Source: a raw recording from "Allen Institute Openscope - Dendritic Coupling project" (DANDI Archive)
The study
Awake, head-fixed mice on a running wheel watch a screen while a two-photon mesoscope records two depths of a visual area at once. The project asks whether coupling between apical dendrites and cell bodies depends on how well visual input matches predictions.

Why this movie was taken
It is one recording of many, not chosen for what it shows, and may be uneventful; this session has regular sequences without violations. Female mouse 647715 (Rbp4-Cre;Camk2a-tTA;Ai93, 153 days), posteromedial visual area (PM); layer 5 pyramidal neurons express GCaMP6f, which brightens as calcium rises with activity. Left: nominal 22 µm, aimed at apical dendrites. Right: nominal 318 µm, aimed at cell bodies. A bright cell can ghost at the same spot in the other panel. Blank screen 0 to 9.9 s, then Gabor sequences ('fixed' block; four 0.3 s images plus 0.3 s blank, every 1.5 s) to 50.1 s. Running speed averages about -2 to 3 cm/s. Excerpt of 160 frames, each averaging 3 raw frames (9.5 Hz), so about 0.31 s apart; motion-corrected and denoised by the authors; fixed contrast per panel, gamma 0.7. Scale not recorded; orientation may be rotated or mirrored.

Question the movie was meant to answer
How does calcium activity in the dendritic and somatic planes vary over time, and does it relate to the stimulus or to the other plane?

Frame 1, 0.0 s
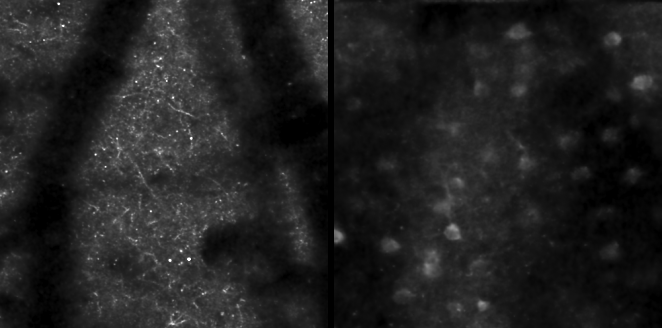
Layer 5 pyramidal neurons of visual area PM are filmed here at two points along the same cell type. Each sends an apical dendrite from its cell body up to a tuft beneath the pia. In other work, the soma sums mostly deeper, feedforward input, while the tuft receives much of the feedback from higher areas; back-propagating spikes and dendritic calcium spikes link the two. GCaMP6f reports the resulting calcium, rising within tens to hundreds of milliseconds and decaying more slowly, so bursts register better than single spikes. The experiment asks whether tuft and soma stay coupled as predictable Gabor sequences arrive.

For now the screen is blank, so any activity is spontaneous or tied to the animal's state. The superficial plane holds a dense mesh of fine dendrites, seen as short segments and bright dots where branches run along or cross the plane, interrupted by broad dark bands that are probably pial vessels. In the deeper plane, a few dozen somata stand out dimly, many with darker centres where GCaMP is excluded from the nucleus. One brighter soma lies below a thin process, possibly its apical trunk. One frame cannot separate high calcium from high expression, so this is the baseline for comparison.

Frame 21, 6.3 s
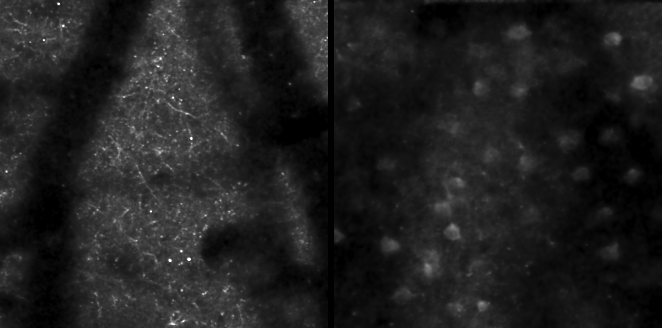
Individual layer 5 neurons are firing spontaneously, each on its own schedule, while the screen is still blank. One soma near the top peaks at 0.6 s and is already fading when the soma below the thin process rises, reaching saturation at 1.3 s. Two others, near the top and lower right, are bright at about 3 s. The process-bearing cell peaks again at 3.5 s, and a cell near the bottom edge follows at 4.1 s. Most have fallen back within about a second, as GCaMP6f does after a brief burst, and by 6.3 s the somatic plane is quiet. The process-bearing cell ends slightly dimmer than it began, so part of its initial brightness was calcium, not just expression.

The tuft plane shows no comparable flash: its brightest dots and branches hold nearly steady, apart from a faint patch over the saturated soma at 1.3 s, probably its ghost. Somatic bursts may not have invaded these branches strongly, but the tufts in view may belong to other neurons, and a small signal could be lost in the dense mesh. With no Gabors yet, internal drive or the animal's state probably caused these events.

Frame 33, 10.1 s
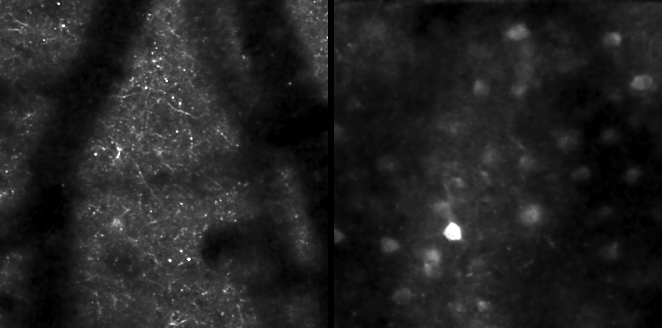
The process-bearing neuron fires another strong burst around the time the first Gabors appear, but it starts too early to be a straightforward response to them. Its soma is slightly raised from 8.8 s and already largely saturated in the 9.8 s frame, which can include at most the first 0.2 s of the first image; it peaks at 10.1 s. Internal drive is therefore likelier. A previously faint, blurred soma to its right brightens only at 10.1 s, so its timing fits a visual response, but most somata stay unchanged. Spontaneous activity was already under way: a left-edge soma and a bottom-edge cell rose at 8.8 s, and the upper cell of the close pair below the process-bearing soma peaked at 9.1 s, before any image.

The tuft plane now shows local calcium too. Separate dots appear from about 8.2 s, an upper-left branch brightens at 9.5 to 9.8 s, and by 10.1 s a short branch left of centre lights up with no bright soma at the matching deep position, so it is probably true dendritic activity, whose parent cell is unknown. The diffuse patch below it lies almost over the saturated soma and is probably its ghost, not evidence of coupling.

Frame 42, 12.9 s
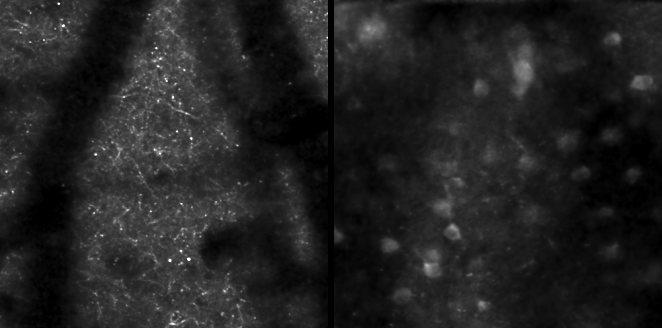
Layer 5 neurons in PM keep firing one after another rather than together with each Gabor sequence. The process-bearing soma falls from saturation at 10.1 s to roughly a third of that signal at 10.7 s, and settles by about 11.3 s. It shows no comparable calcium at 12.0 s, about 0.6 s into the second sequence, so the Gabors do not drive it reliably.

Meanwhile, activity moves to other cells: a soma near the top edge fades as one just below it rises at 10.4 s and stays bright from 10.7 to 11.3 s. The lower neuron beneath the process-bearing cell, quiet throughout the blank, peaks at 12.0 s while its neighbour stays dim, so these are two cells that can fire separately. At 12.9 s two blurred, probably out-of-focus cells brighten; the third sequence is only starting, so it probably did not drive them.

In the tuft plane, the short branch returns to baseline by 10.7 s without spreading. The diffuse patch disappears as the soma dims, consistent with a ghost. Coupling remains undemonstrated.

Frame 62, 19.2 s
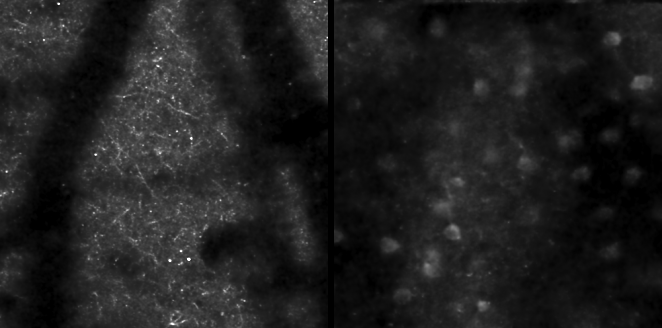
Several layer 5 neurons are active together for the first time since the Gabors began, but later sequences do not bring the group back. At 13.6 s, about 0.7 s into the third sequence, the lower cell of the close pair saturates while a right-hand soma and one above the process-bearing cell brighten; a second right-hand soma follows at 13.9 s. By 15.1 s they have largely faded, and different somata are raised. At 17.0 s, late in the fifth sequence, the group is quiet, so a fixed stimulus-locked response looks unlikely. Shared input or a brief change of state could explain it, as could chance.

At 17.3 to 17.7 s the process-bearing and left-edge cells fire together, starting in the gap between sequences. One blurred cell active at 12.9 s rises again at 18.3 s, at a different sequence phase.

In the tuft plane, a short upper segment flashes for one frame at 15.4 s, and an upper-left branch brightens weakly at 18.3 s. Both are thin, unlike the faint patch matching the saturated soma at 13.6 s, probably a ghost. A soma is raised at nearly the same lateral position as the second branch, but bleed-through or coincidence could explain that pairing.

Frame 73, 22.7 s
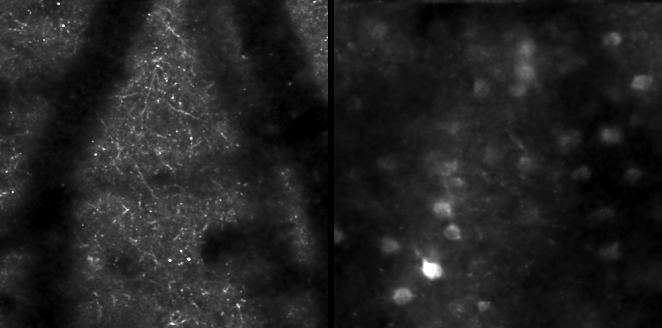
Several layer 5 neurons become active together again, after about two seconds of sparse firing. A blurred soma near the top left rises weakly alone at 19.9 s and one on the right at 20.8 s. The process-bearing and left-edge cells then brighten together at 21.8 s, just before a sequence, repeating their pairing at 17.3 s. They are fading when the lower cell of the close pair saturates from 22.4 s. A short process also becomes visible at its edge, probably a proximal dendrite filled by the same burst. By 22.7 s the cell above the process-bearing soma, one near the bottom left, one on the right and blurred cells farther up brighten too.

This partly repeats the 13.6 s group and starts at a similar sequence phase (about 0.5 versus 0.65 s), but the group was quiet 1 s into the preceding sequence. Intermittent shared input fits better than a response to every sequence.

In the tuft plane, a spot near the lower right is bright from 22.1 to 22.7 s, and a thin branch near the top brightens faintly from 22.4 s. No soma brightens at matching positions, so these are probably true dendritic signals, roughly coincident with the somatic group but from unknown parents. The lower-left patch near the saturated soma may be its ghost.

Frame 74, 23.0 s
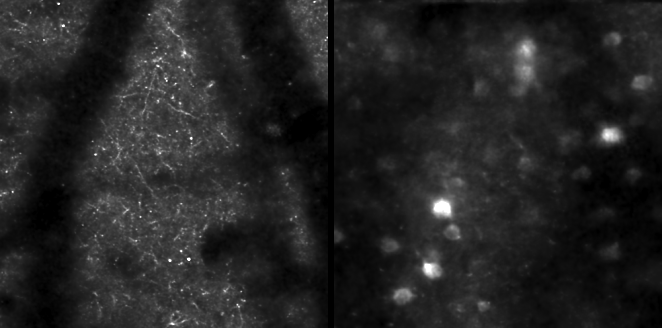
The layer 5 group event continues, but its members peak at different times. The cell above the process-bearing soma and the bright soma on the right climb to saturation or near it, while the lower cell of the close pair falls from its peak. Several dimmer somata also fade, so a shared rise in brightness or focus shift cannot explain this. Staggered bursts on a common, brief input are more likely. The upper of the blurred cells brightens too. This is about 1.1 s into the sequence, during the fourth Gabor, so visual drive remains possible, but nothing here separates it from a change of state.

In the tuft plane, a short branch at the upper right and a spot above it brighten. The branch has no matching bright soma and is probably dendritic; the spot lies close to the blurred cells, so its source is uncertain. A faint patch over the right soma is probably a ghost. The lower-left patch fades with its soma, supporting the same reading.

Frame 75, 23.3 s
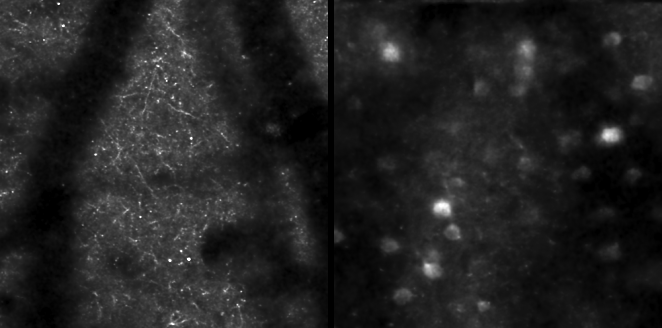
The group event is winding down while one more layer 5 neuron joins late. A soma near the top left, barely above background at 23.0 s, is bright by 23.3 s, so it probably began a burst within that step. It is separate from the blurred top-left cell that rose weakly at 19.9 s, and had shown no clear burst before. Its rise comes about 1.4 s into the sequence, around the blank gap, well after the group began, so it is a late recruit rather than a response to the same Gabor.

The earlier members are losing calcium at different rates. The cell above the process-bearing soma drops from saturation, and the lower cell of the close pair, the bottom-left soma and the blurred cells dim, while the right-hand soma stays high. Lingering brightness may reflect slow GCaMP6f decay or continued spiking.

In the tuft plane, the short upper-right branch returns to near baseline. No dendrite, or ghost, brightens over the newly active soma, so this burst adds no evidence of soma–tuft coupling.

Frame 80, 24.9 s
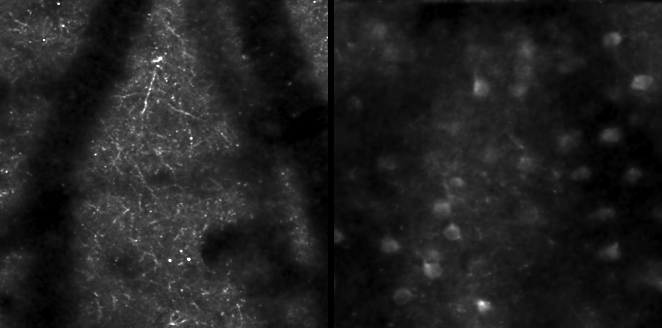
A tuft branch and a layer 5 soma at nearly the same lateral position become active together, the best candidate for soma–tuft coupling so far. Both are near baseline at 24.6 s; by 24.9 s the branch is bright along its length, most strongly at its upper end, while the soma and a short process at its edge, perhaps the base of a dendrite, rise moderately. Bleed-through explains this poorly: the branch's brightest part leaves no ghost below, and the soma's blurred shape could not produce a thin branch. Apical dendrites often ascend almost vertically, so one cell could own both, through either a back-propagating burst or a dendritic calcium spike. Their order is unresolved, and a second soma near the bottom edge saturates in the same step, so chance or another parent remains possible.

Before this, the group's calcium decayed, apart from a lower-right soma active from 23.6 to about 24.3 s, and no group returned with the 23.4 s sequence. The new burst coincides with the next sequence's onset, probably too early for a response to its first image.

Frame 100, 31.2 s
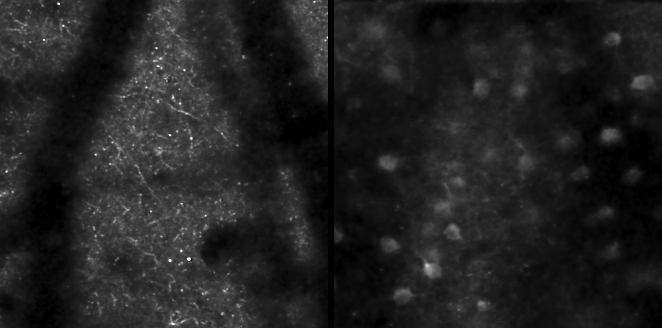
The soma–tuft candidate strengthens briefly, then the lower cell of the close pair fires repeatedly. At 25.2 s the candidate branch brightens further as its soma saturates, so the two rise in step. The branch then fades by 25.8 s while the soma decays more slowly, as faster calcium clearance in thin dendrites would predict. At 25.5 to 25.8 s several other tuft branches light up together, the most widespread tuft event so far, one of them near a blurred soma that rises at the same time. This suggests shared drive, although the parents are unknown.

The process-bearing and left-edge cells fire together again at 26.5 s. The lower cell then saturates by 27.1 s, filling the adjoining process again, falls by 28.1 s, and is high from 28.4 to 29.3 s and from 29.9 to 30.3 s. These bursts start 0.4 to 0.6 s into three consecutive sequences, like its rises at 12.0, 13.6 and 22.4 s, so a response to the second or third Gabor is plausible, although it skips several sequences. An upper tuft branch flashes at 28.4 to 28.7 s with the second burst. Bottom-left, right-hand and left-hand somata peak at 30.6 to 30.9 s and then decay. The lower cell's strong bursts leave only a diffuse matching patch, probably a ghost.

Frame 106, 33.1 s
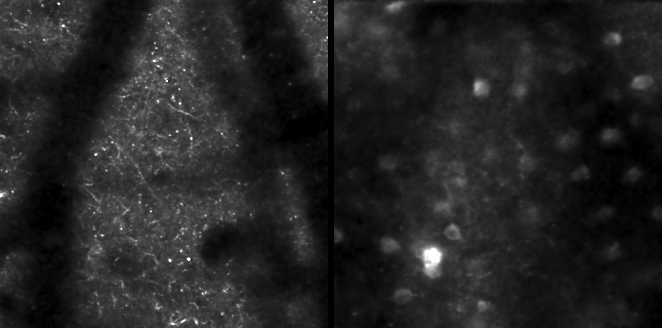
The two neurons of the close pair take turns bursting, showing that neighbouring layer 5 cells can be recruited independently. The lower cell brightens slightly at 31.8 s, saturates at 32.2 s and is falling by 32.5 s. The upper one, faint since its burst on the blank screen at 9.1 s, rises at 32.8 s and saturates at 33.1 s. The lower cell has now burst in four consecutive sequences, but this burst starts about 0.9 s in and peaks in the blank, so its timing is loose. The upper cell rises about 0.4 s into the next sequence, which could be visual or spontaneous.

The coupling-candidate soma jumps at 32.2 s and nearly saturates at 32.5 s, yet the branch that rose with it at 24.9 to 25.2 s stays dark, as it did during this soma's burst at 0.6 s. Either the branch belongs to another neuron or only some bursts reach it; in V1, about 40% of layer 5 somatic events fade before the tuft [PMC6974354].

In the tuft plane, several short segments near the bottom flash at 32.8 s as the upper cell rises, then largely fade by 33.1 s. They lie to one side of that soma, so bleed-through is unlikely, but shared parentage is only a guess. A left-edge dendritic spot also brightens, with no matching soma.

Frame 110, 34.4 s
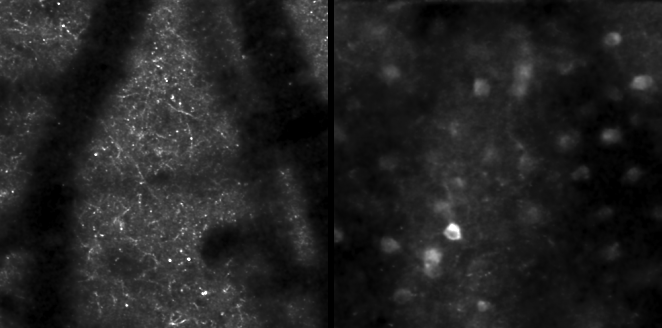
The process-bearing neuron fires its strongest burst since 10.1 s, and this one starts before a sequence rather than after it. Its soma is near baseline at 33.4 s, already rising at 33.7 s in the blank gap, saturated at 34.0 s and still bright at 34.4 s. The first image of the next sequence, due at about 33.9 s, therefore cannot have started it. Its smaller bursts at 17.3, 21.8 and 26.5 s also began around the gap, so anticipation or a delayed response to the last Gabor is possible, but four cases are few and it skips most gaps. Unlike those three, this burst comes without the left-edge soma. The upper cell of the close pair decays steadily, while a top-left soma peaks at 34.0 s and a blurred cell brightens at 34.4 s, so activity is again passing between cells.

In the tuft plane, the left-edge spot fades quickly. A lower spot brightens by 33.7 s and persists with no matching soma, so it is probably dendritic. By 34.4 s a fuzzy, branched signal lies almost over the process-bearing soma. The same patch appeared with this cell's bursts at 1.3 and 10.1 s, so it is probably mostly a ghost, and coupling remains unproven.

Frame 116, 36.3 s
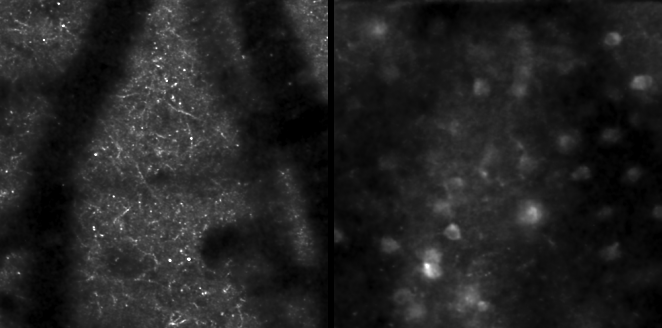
Layer 5 activity passes to a new set of neurons as the process-bearing cell finishes its burst. Its soma brightens further at 34.7 s, probably with more spikes, then decays to near baseline by 35.9 s. A blurred cell to its right, last bright at 10.1 s, rises as a blurred cell below the bottom-left soma flares and partly fades. By 36.3 s the lower cell of the close pair, a blurred cell near the bottom and a top-left soma have joined. The lower cell's rise, about 0.9 s into the sequence, is later than most of its earlier ones, and it stayed dim throughout the preceding sequence, so its timing is not fixed.

In the tuft plane, a thin branch above the process-bearing soma and a row of segments near the bottom brighten sharply by 35.6 s and largely fade by 36.3 s. The branch peaks while the soma beneath is fading, so this is true dendritic calcium rather than a ghost. It could be a local dendritic event or belong to another cell. Both tuft signals precede the visible somatic group by about one frame, but nothing links them to those somata.

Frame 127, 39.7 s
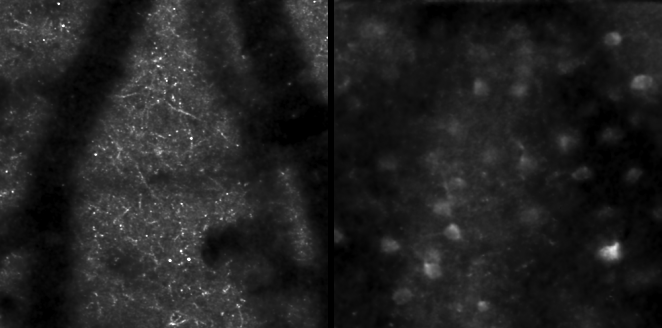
Layer 5 activity in PM returns to single cells bursting in turn once the 36.3 s group subsides. By 36.9 s the lower cell of the close pair and both blurred cells have lost most of their calcium, while the top-left soma brightens further before fading. The lower cell is near baseline at 37.5 s, bright and partly saturated by 37.8 s with the short process at its edge, and is largely down by 38.5 s. This rise, 0.9 s into the sequence, matches the previous one but comes later than most of its earlier bursts, and it is not raised at 0.7 or 1.3 s into the next.

Two right-hand somata then fire: one rises at 38.8 s, the lower-right one at 39.7 s after a smaller rise at 38.1 s. Both rises of the latter fall in or near the blank gap, whereas its earlier bursts came on the blank screen and during Gabors, so spontaneous drive is likelier than any single image.

The tuft plane shows no clear new branch event; the bottom segments remain faint or steady, so these somatic bursts provide no evidence of coupling.

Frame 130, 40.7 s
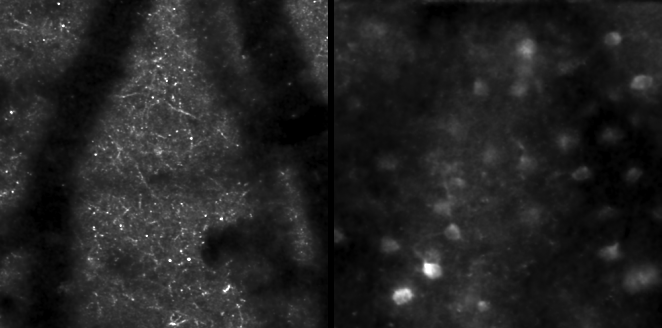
Activity in layer 5 of PM shifts from one neuron to a small, staggered group. As the lower-right soma decays, the lower cell of the close pair rises by 40.0 s, saturates at 40.3 s and is falling by 40.7 s. Its burst begins around sequence onset and peaks about 0.4 s in, so a preference for mid-to-late Gabors now looks doubtful for this cell; irregular spontaneous bursting may explain its timing as well. The base of its edge process brightens in proportion with the soma, so the burst fills both together within this frame rate. The bottom-left soma follows, rising at 40.3 s and climbing further by 40.7 s, when a soma near the top brightens too; a blurred cell at lower right rises over the same steps. Shared input could recruit them in turn, but so could chance.

In the tuft plane, a short branch at lower right rises at 40.3 s and strengthens at 40.7 s. No soma lies beneath it, so this is probably dendritic calcium; its timing resembles the bottom-left soma's, but their parentage is unknown.

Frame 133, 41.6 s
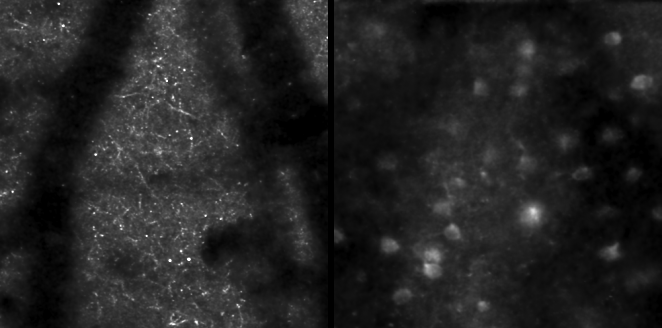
Layer 5 activity keeps passing between cells as the 40.7 s group winds down. The bottom-left soma loses most of its calcium by 41.3 s, and the soma near the top peaks around 41.0 s before dimming. The soma left of the close pair rises at 41.0 s and peaks at 41.3 s. The blurred cell right of the process-bearing soma, active at 10.1 and 36.3 s, flares again. Its rise by 41.3 s falls in the blank gap, so the next sequence, due at about 41.4 s, did not trigger it. A small spot above brightens in the same step and fades, as it did with this cell at 36.3 s, so it may be a dendrite of the same neuron crossing this plane.

By 41.6 s the upper cell of the close pair rises while the lower one decays, repeating the order seen at 32.2 to 33.1 s. Both rises come early in a sequence, but the upper cell also burst on the blank screen at 9.1 s, so visual drive is not established.

The lower-right tuft branch is almost dark by 41.0 s. One short segment near the bottom, among those that flashed with the upper cell at 32.8 s, brightens at 41.6 s; the others stay dark.

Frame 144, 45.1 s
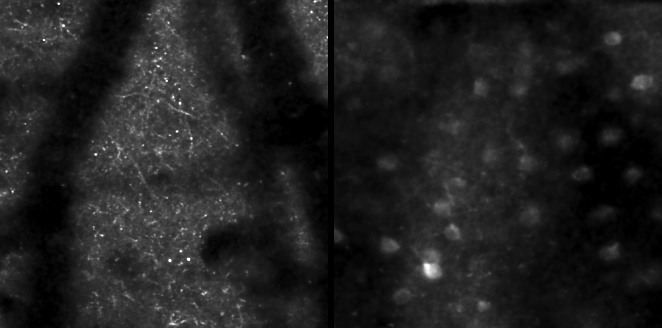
Layer 5 bursts keep moving between small sets of neurons, and no set recurs at the same point in successive sequences. As the blurred cell right of the process-bearing soma fades, a sharply focused right-hand soma flares at 41.9 s, about 0.5 s into the sequence, and a blurred one above it peaks at 42.2 s. Both have lost most of this calcium by 42.9 s, when a left-edge soma is bright. Two other blurred cells are active at 43.5 s; the central one fades by 43.8 s, the left one more slowly. Different spike counts or continued firing could explain the difference.

The upper cell of the close pair peaks at 41.9 s and then decays. Its lower neighbour rises slightly at 43.2 s, about 0.3 s into a sequence, and peaks more strongly at 45.1 s, about 0.7 s into the next, but stayed dim at a similar phase at 42.2 s, so its timing remains unreliable.

In the tuft plane, the upper branch that flashed at 28.4 s brightens again at 41.9 s with no matching soma, then fades by 42.6 s. This is probably dendritic calcium; its coincidence with the two right-hand somata does not establish parentage.

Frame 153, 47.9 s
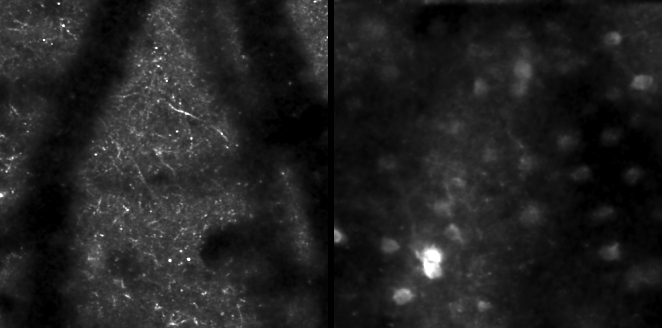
Both neurons of the close pair are now saturated together, after mostly taking turns. The lower cell fades by 45.4 s, the upper one saturates by 46.0 s and decays, and the lower rises again by 47.3 s, dipping before the joint burst. By 47.9 s both are saturated, about 0.5 s into the sequence, with a short process filled at the upper cell's edge. Shared input could recruit both, but their earlier independence argues against obligatory coupling. At 46.0 s, only 0.1 s into the preceding sequence, the blurred cell right of the process-bearing soma also flared with the upper cell, too early for a straightforward visual response.

More neurons join around the paired burst: a blurred cell near the top rises by 47.3 s, still in the blank gap, then left-edge and bottom-left somata by 47.9 s.

The tuft plane joins in. By 47.9 s the upper branch brightens along much of its length, the bottom segments that flashed with the upper cell at 32.8 s light again, and so do left-edge dendrites. None matches a bright soma, so these are probably true dendritic signals. The bottom set might belong to the upper cell, but it stayed dark during that cell's strong burst at 46.0 s, so parentage is open. A faint patch over the pair is probably its ghost.

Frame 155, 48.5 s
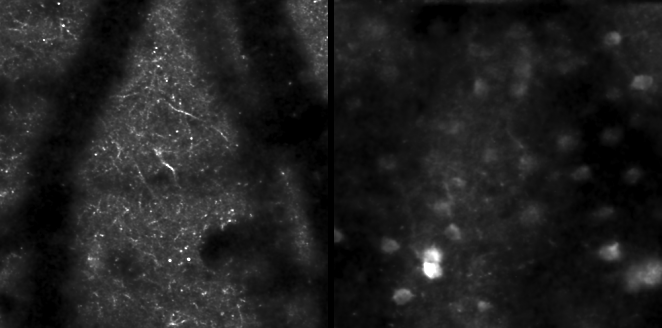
The group event at 47.9 s breaks up as layer 5 activity moves to other cells, again in staggered order. Out-of-focus cells at the lower-right edge flare by 48.2 s, about 0.8 s into the sequence, and remain bright at 48.5 s, when the sharper lower-right soma above them rises with the short process at its edge. The bottom-left soma peaks at 48.2 s; by 48.5 s it, the left-edge and the top cells have lost most of their extra calcium. In the close pair, the upper cell dims clearly by 48.5 s while the lower stays bright, so even a shared burst ends separately in each cell.

Tuft calcium also shifts between branches while several are active at once, as at 25.5 s. The upper branch brightens further to a peak at 48.2 s and then fades, while a separate short branch below it starts rising at 48.2 s and is brightest at 48.5 s. No bright soma matches it, so this is probably dendritic calcium, from the same or a different neuron. Several dots beside the dark round gap brighten too. Many branches and many somata active in the same second suggest a common drive to both planes. The patch over the pair strengthens and fades with it, supporting a ghost.

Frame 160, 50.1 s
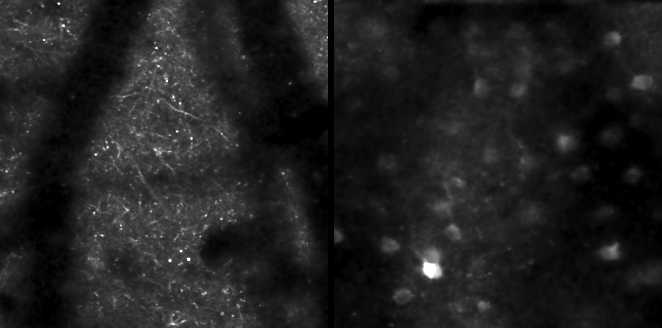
The lower cell of the close pair bursts again alone, so its joint burst with the upper cell did not lock them together. Both lose calcium through 49.2 s; then the lower saturates by 49.8 s while the upper stays near baseline. This rise, about 0.9 s into the sequence, recalls several earlier ones, but the cell's missed sequences and off-phase bursts leave any visual preference unproven. A right-hand soma rises in the same step and is slightly dimmer by 50.1 s. The lower-right soma peaks at 48.9 s, declines about as fast as the blurred cells below it, then rises again at 49.8 s.

In the tuft plane, the short branch loses most of its calcium by 48.9 s, much faster than most somata do, and the upper branch is near baseline by then too. No clear branch event accompanies the renewed somatic burst.

Overall, the movie shows irregular bursting in changing sets of neurons, from before the Gabors onward, and brief tuft signals that tend to come when more somata start bursts. That relation could reflect shared input or state. The movie establishes neither consistent stimulus locking nor coupling within any one cell; both would need many more repeats and identified parent cells.

